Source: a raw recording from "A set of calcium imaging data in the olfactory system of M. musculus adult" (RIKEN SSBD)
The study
The collection holds two-photon GCaMP recordings from olfactory sensory neurons and from mitral/tufted cell dendrites in olfactory bulb glomeruli of living mice under controlled nasal airflow. Series vary airflow rate, odor, dilution, and periodic versus continuous airflow.

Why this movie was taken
It is one trial of a concentration series in a tracheotomized mouse with GCaMP3 in mitral/tufted cells (glomerular dendrites, inferred). The odor is a mixture containing benzaldehyde at 1:2700, inferred from the label 'Bzmix2700'; 'Val' in the file name suggests a second component, but its identity and the proportions are unsure. Artificial sniffing is about one cycle per 0.6 s (inferred). Odor times are not recorded; onset near 55 s is inferred from signals in sampled trials of the series. Both panels show the same 509 x 24 µm strip. Top: gray fluorescence, lightly smoothed. Bottom: blurred dF/F against the 48-53 s mean; black no change, red +30%, yellow +80%, white +150% or more (clipped), blue -25%, cyan -50%. There are 207 frames, 0.106 s apart, each the mean of 3 scans, covering 48.0-69.8 s of a 73 s recording. No motion, bleaching or detector-offset correction.

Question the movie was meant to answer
Does mitral/tufted cell fluorescence change around odor presentation, and if so where along the strip, when, in which direction, and with any sniff-cycle rhythm?

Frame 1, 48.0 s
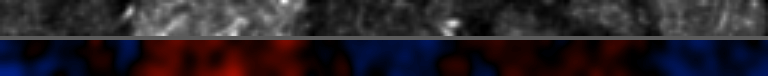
The strip probably crosses several olfactory bulb glomeruli, where mitral and tufted cells spread their apical dendritic tufts. In the mouse bulb generally, sensory axons expressing one odorant receptor converge on a glomerulus and release glutamate onto these tufts. Periglomerular and short-axon cells shape the drive through inhibition. Depolarization admits calcium, which brightens GCaMP3, whose slow decay smooths individual spikes into a summed signal. Because tracheotomy separates nasal airflow from breathing, the artificial sniff sets when odor, and airflow pressure itself, reaches the sensory neurons. The trial asks which tufts the benzaldehyde-containing mixture excites or suppresses, and whether they follow the roughly 0.6 s cycle.

The dendrites are now in their pre-odor state, which is not silent. One densely labelled tuft zone about 110 µm wide, plausibly one glomerulus, sits about 8% above its own 48-53 s mean, and the zone just before the right end about 3% above, while the middle tufts and both ends of the strip are 3-5% below. The rise fills the dense zone and stops near its borders, suggesting shared ongoing input, perhaps a sniff-locked airflow response. One frame cannot separate that from spontaneous activity, and deviations this small may be noise or tissue motion. Bright resting fluorescence alone could reflect more GCaMP3 or denser dendrites.

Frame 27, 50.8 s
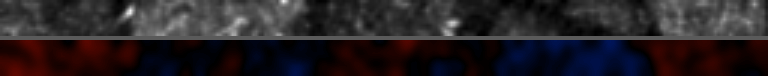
Before the inferred odor onset, the mitral/tufted dendrites already fluctuate in glomerulus-sized groups that alternate. The dense tuft zone crests about 6-11% above its mean near 48.5, 49.2, 49.7 and 50.3 s, and the zone just before the right end crests with it to within about a frame, more weakly at 2-5%. The middle and end tufts rise in roughly the opposite half of the cycle, near 48.3, 49.0, 49.5, 50.1 and 50.7 s; the right-end tuft swings most, reaching about +15% at 49.0 s.

These crests repeat every 0.6 s or so in each group, so airflow-locked drive now looks likelier than the random spontaneous activity left open at 48.0 s. In other work, air movement without odor drives sniff-locked activity, partly by mechanosensation in sensory neurons (PMC7378796), and airflow excites about half of glomeruli at the sensory-axon level (PMC13116878). Input timing and local inhibition probably set the different phases. Dips below the mean are therefore probably cycle troughs, not proof of suppression. Fine dendritic landmarks stay in place, arguing against sideways motion, though axial movement remains possible.

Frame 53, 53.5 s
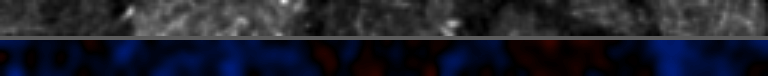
The mitral/tufted dendrites continue their baseline rhythm, with no lasting response that could be attributed to odor. Each zone keeps the same place in a cycle of about 0.6 s through successive repeats: near 50.8 and 52.5 s the left-end and middle tufts are up 3-6% while the zone just before the right end is 4-7% down, and near 51.7 and 53.5 s that zone is up and the ends are near or below their means. This repetition strengthens the case for drive locked to artificial sniffing, though an airflow trace would be needed to prove it.

The dense tuft zone and the zone before the right end form one timing group, with the dense zone leading by just under 0.1 s. The middle and right-end tufts run close to half a cycle away, and the left-end tuft leads by about 0.2 s. Different input timing or local inhibition probably staggers them.

At 53.1 s the dense zone falls about 10% below its mean while the middle tufts are slightly raised. It is back at its mean by 53.3 s, so this is a cycle trough, not sustained inhibition. The right-end tuft's cycle is drifting downward, its troughs reaching about -12%.

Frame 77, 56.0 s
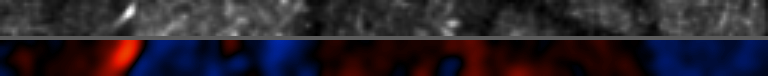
A thin process at the edge of the dense tuft zone has probably just admitted calcium. It cycles within a few percent of its mean, mostly below it, through 55.8 s, then rises over two successive frames to about +16% at 55.9 s and +35-40% at 56.0 s, while the dense zone beside it falls below its mean. It may be a mitral or tufted dendrite running between glomeruli, so its drive need not match that of the neighbouring tuft. The timing, just after the inferred onset, makes an early odor response plausible; two frames make a noise spike unlikely but cannot exclude a spontaneous burst or a small axial shift.

The broader tufts keep their staggered rhythm: the dense zone crests each cycle at 53.9, 54.6, 55.1 and 55.7 s, by about 6-9%, while the middle tufts crest between those times at 54.3, 54.9, 55.4 and 56.0 s. The right-end tuft averages about 6% below its mean, with crests barely reaching it, suggesting a slower decline than a cycle trough. Because it starts before 55 s, odor-evoked inhibition is unlikely to have begun it; reduced input or focus drift could.

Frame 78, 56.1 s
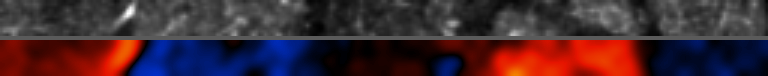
The mitral/tufted dendrites just before the right end have probably begun responding to the odor. Within about 0.1 s, a zone roughly 95 µm wide climbs from about +4% to +30%, with one spot near its left edge higher still; no pre-odor crest there exceeded about +10%. The tufts visibly brighten in raw fluorescence too. Both denser patches and the fainter neuropil between them rise together, so they probably belong to one glomerulus, though neighbours receiving near-synchronous input are possible. Such a steep, shared step suggests that one sniff delivered a volley of sensory input, with calcium entering across many dendrites at once.

The left-end tuft rises in the same frame, to about +13%, already above its pre-odor crests. The response is still selective: the dense tuft zone sits about 10% below its mean and the right-end tuft also remains low. The thin process stays up, near +43%, having started one or two frames before the strong zone. Odor timing is inferred, however, so an unusually large airflow-locked peak remains possible until later cycles show whether this lasts.

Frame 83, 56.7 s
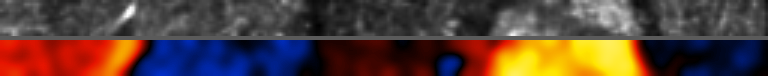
The mitral/tufted dendrites just before the right end now show a response that outlasts one sniff. They climb from about +30% to +70% by 56.3 s and +90% at 56.4 s, with the right-hand patch near +100%, then sag only to about +76% before turning up again at 56.7 s. This makes an unusually large airflow peak less likely. Calcium probably enters faster than it is cleared, with slow GCaMP3 decay smoothing the cycles.

The left-end tuft answers each sniff separately. It reaches about +17% at 56.3 s, twice its largest pre-odor crest, sags to +8% at 56.5 s, then jumps to about +27% by 56.7 s, so the second volley adds more calcium than the first. The thin process also climbs, to nearly +60%.

The dense tuft zone stays about 10-14% below its mean for a full cycle without its usual crest of 6-9% above it, so a simple trough no longer suffices. Lateral inhibition through periglomerular or short-axon cells is plausible, although reduced input or focus drift remains possible. The middle and right-end tufts still make small cyclic shifts around or below their means.

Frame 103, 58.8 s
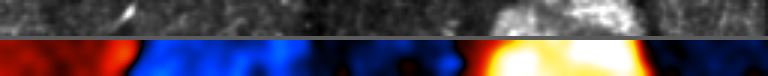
The mitral/tufted dendrites just before the right end are in strong, sustained excitation. Their signal climbs in steps, one per sniff, cresting at about +112% at 57.0 s, +128% at 57.5 s and +132% at 58.2 and 58.8 s, with troughs about 15-20 points lower. The right-hand patch passes the +150% display limit in places from 57.5 s, so its true crests are hidden. Calcium entry with each sniff probably adds to what remains from the last, so slow GCaMP3 decay leaves only a shallow ripple on a plateau.

The left-end tuft keeps a clearer rhythm, cresting near +37-39% at 56.8 and 57.4 s, +34% at 57.9 s and +26% at 58.6 s, and falling to about +13-20% between, so its weaker drive decays further between sniffs. The thin process ripples between about +60% and +40% with its crests declining only slightly, so it remains active.

The dense tuft zone deepens from about -11% to -22%, with a much reduced ripple. Lateral inhibition or reduced sensory input could cause this. The right-end tuft lifts to about +8% at 57.5 s, so its earlier decline was not lasting, which argues against steady focus drift there.

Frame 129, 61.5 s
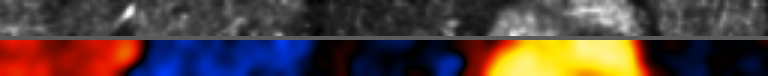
The mitral/tufted dendrites just before the right end have stopped climbing and now ride a plateau that is starting to sink, as calcium entry per sniff falls slightly short of clearance. Their crests slip from about +133% at 59.3 s to +128, +125 and +121% at 60.0, 60.6 and 61.1 s, and the troughs from +113% to +89%. The less bright neuropil between the two patches, which does not clip, declines in the same way, so this is not a display effect. Early receptor adaptation or growing inhibition could cause it.

The left-end tuft stays rhythmic, cresting near +31% at 59.2 and 59.7 s and then more weakly, at +18-25%, with troughs near +7-17%. It crests about 0.15 s before the strong zone, so a stagger persists after odor onset, probably through different input latency or local inhibition.

The dense tuft zone stays suppressed through all phases, easing only from about -22% to -14% at its crests, which favors sustained inhibition or lost input over a trough. The thin process ripples between about +30 and +55%, slowly weakening; the right-end tuft stays a few percent below its mean, so drive remains glomerulus-selective.

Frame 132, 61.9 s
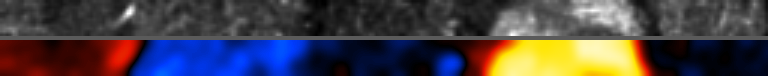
The left-end tuft is in its falling phase between volleys of input, while the strongly driven dendrites just before the right end take in another pulse of calcium. The left-end tuft drops from about +23% to +9% in roughly 0.3-0.4 s, so calcium entry there has probably almost stopped and clearance plus GCaMP3 decay sets the slope. The thin process beside it falls faster, from about +44% to +24% by 61.8 s, and turns up again while the left-end tuft is still falling, again following its own timing.

The strong zone rises as the left-end tuft falls, cresting at about +113% at 61.8 s before easing to +100% at 61.9 s. That crest is about 12 points below the one two cycles earlier at 60.6 s, which fits a slow loss of drive through adaptation or inhibition. The left-hand patch gains about 18 points and the right-hand patch about 30, so the two patches need not be driven equally.

The dense tuft zone slides from about -14% to -21% over the same frames, a small ripple on its lasting suppression. A trough in its own sensory input could explain that, as could rhythmic inhibition from active glomeruli.

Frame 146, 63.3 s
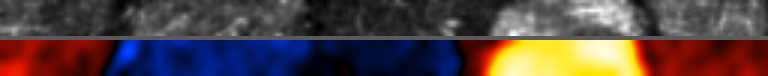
Three groups of dendrites change state together from about 62.0 s. The thin process beside the left-end tuft loses the calcium signal it had carried since about 56 s: it is near +30% at 62.1 s, about +5% by 62.4 s, and below its mean at roughly -22% by 63.0 s, fading in raw fluorescence too. Its drive has probably ended, and clearance with GCaMP3 decay carries the signal down over about a second. Ending below baseline suggests some pre-odor activity has also been lost, through inhibition or weaker input; a local axial shift could mimic this, though nearby dendrites keep their pattern.

At the same time the right-end tuft, a few percent below its mean since about 58 s, jumps to about +15% within two frames and crests at 62.2, 62.7 and 63.3 s. The rise spans the whole tuft without changing its fine structure, so it is probably new excitation or release from inhibition. Odor offset near 62 s could explain both changes, since cells around glomeruli are known to respond at offset (PMC3578271), but odor times are not recorded.

The dense zone eases from about -23% to -11%, lifting in step with the strong zone's crests. The strong zone itself recovers slightly, from about +113% to +121% at 62.9 s, still below its 58-59 s level. The left-end tuft keeps its rhythm but weakens to crests of +12-19%.

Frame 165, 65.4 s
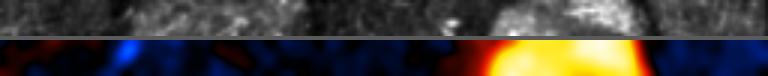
The mitral/tufted dendrites of the dense tuft zone are escaping their suppression and regaining a sniff rhythm. Their crests climb almost every cycle, from about -6% at 63.4 s to -3% at 64.1 s and -1 to -2% at 64.7 and 65.2 s, while the troughs shallow from -15% to -12%. The swing per cycle is now near its pre-odor size and in step with the strong zone. Fading inhibition or returning sensory input would let each volley show again. Because the strong zone is still near +100%, its activity alone does not set the dense zone's suppression.

The strong zone is weakening steadily, its crests falling from about +119% at 63.6 s to +104% at 65.4 s and its troughs from +92% to +75%. Each sniff still lifts it by about 25 points, so the loss is mainly in the calcium carried between sniffs.

The right-end tuft's excitation is transient: it peaks near +21% at 63.9 s, then crests lower each cycle and is about 7% below its mean by 65.4 s. The left-end tuft's crests weaken from about +17% toward its mean. The thin process stays near -25% without a clear rhythm, consistent with lasting loss of input or a small local focus shift.

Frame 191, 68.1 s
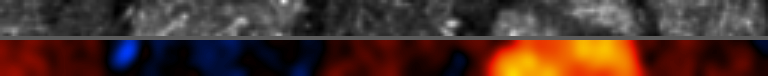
The strongly driven mitral/tufted dendrites are losing the sustained part of their odor response. Their troughs fall from about +71% at 65.7 s to +53% at 68.0 s and their crests from +98% at 65.9 s to +83% at 67.7 s, yet each sniff still lifts the signal by 25-30 points, slightly more than on the plateau. So volleys still arrive, while less calcium is carried over between them. Odor offset or receptor adaptation could cause that; without odor times they cannot be separated, and indicator nonlinearity may have flattened the earlier ripple.

The dense tuft zone first crests above its mean at 65.9 s, by about 3%, and reaches about +10% at 67.1-67.7 s with troughs near -3 to -8%, a swing like that before odor. The middle and right-end tufts rise in the opposite phase, so the pre-odor alternation has largely returned as inhibition fades or input recovers.

The thin process stays about 20-25% below its mean while its neighbours recover. The dense tufts touching it have regained nearly their pre-odor fine structure, which makes a focus shift confined to the process less likely than a lasting loss of its input or local inhibition.

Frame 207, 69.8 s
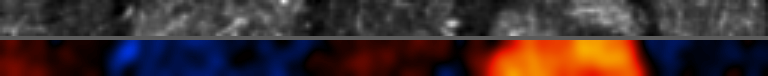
The strongly driven mitral/tufted dendrites are still taking in calcium with each sniff, over a tonic component whose fading has slowed. They crest near +79% at 68.3 s and +76% at 68.9 and 69.5 s and fall to about +45% between, a deeper ripple than on the earlier plateau. GCaMP3 decay alone would not lift the signal each cycle. Continued odor, lingering odor or airflow drive could, although these lifts are several times larger than the airflow-like ripple of the pre-odor period, so odor has probably not wholly stopped acting. I cannot place odor offset.

The dense tuft zone now swings from about -8% to +7%, its pre-odor size, cresting with the strong zone, which supports release from its suppression. The middle and right-end tufts mostly peak in nearly the opposite phase, and the left-end tuft, still averaging about 6% above its mean, crests about 0.2 s before the strong zone, so the pre-odor stagger persists. The thin process stays near -20%, with no clear recovery before the movie ends.

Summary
Sensory axons carrying odor and airflow signals excite mitral/tufted dendrites within glomeruli, while local interneurons can inhibit them. Calcium entry brightens GCaMP3. From 48 to about 55.8 s, glomerulus-sized dendritic zones fluctuated by a few percent to 15% in a staggered rhythm of 0.6 s, probably driven by artificial sniffing. A thin process beside the dense tuft zone rose at 55.9-56.0 s, and at 56.1 s the dendrites just before the right end rose steeply and the left-end tuft more weakly. The strong zone reached about +90% by 56.4 s and crests near +133% by 58.2 s, with parts clipped at +150% from 57.5 s, as calcium entry probably outpaced clearance. Its crests then slipped to about +113% at 61.8 s, recovered briefly to +121%, and fell to about +76%, with troughs near +45%, by 69.5 s. The dense tuft zone fell from 56.0 s, to about -23% at 62.0 s. From 62 s the thin process dropped below baseline, the right-end tuft rose transiently to about +21% (63.9 s), and the dense zone began to recover, first cresting above its mean at 65.9 s.

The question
Partly answered. Mitral/tufted fluorescence clearly changes shortly after the inferred odor onset. Strong excitation fills a zone about 95 µm wide just before the right end from 56.1 s, with weaker excitation at the left end, cresting near +39% at 57.4 s. The dense tuft zone decreases (56-65 s), and the right-end tuft shows a late, brief increase (62-64.5 s). A 0.6 s rhythm is present in every zone before onset, persists on the plateau and is deepest in the strong zone after 65 s. Before odor, the dense and strong zones crest nearly together and the middle and right-end tufts about half a cycle away. Without odor times, an airflow trace or a blank trial, odor causation, latency and sniff-locking remain inferred. Clipping hides the true peak, the uncorrected detector offset probably makes all percentages too small, and axial motion may contribute to decreases.

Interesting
1. The dense tuft zone starts to regain its rhythm at 62.9-64.1 s while the strong zone is still near +120%. Its suppression may therefore come from other glomeruli, adapting inhibition or altered sensory input. I am moderately confident of the dissociation, but not of its cause. Imaging sensory terminals and dendrites together, with GABA receptors blocked locally, would separate these.

2. The thin process falls and the right-end tuft rises together at about 62 s, six seconds after the response began, as the dense zone starts to recover. An odor offset there would explain all three, but the strong zone fades only slowly, so confidence is low to moderate. Recording the odor valve and varying odor duration would decide. The process ends about 20-25% below baseline while the adjacent dendrites regain their fine structure, so lost input seems likelier than a focus shift; a reference fluorophore would test that.

3. In the strong zone, each sniff's rise stays at 25-30 points, slightly larger than on the plateau, while the floor beneath it falls. The sustained and sniff-locked parts of the response may therefore decline separately, although indicator nonlinearity could flatten the plateau ripple. Zones also keep different phases before and during the response, so timing may mark glomerular identity. I am confident of the stagger and moderately confident of the rest. Repeated trials aligned to recorded airflow, including odor-free airflow and nasal occlusion, with a faster, more linear indicator, would test both.

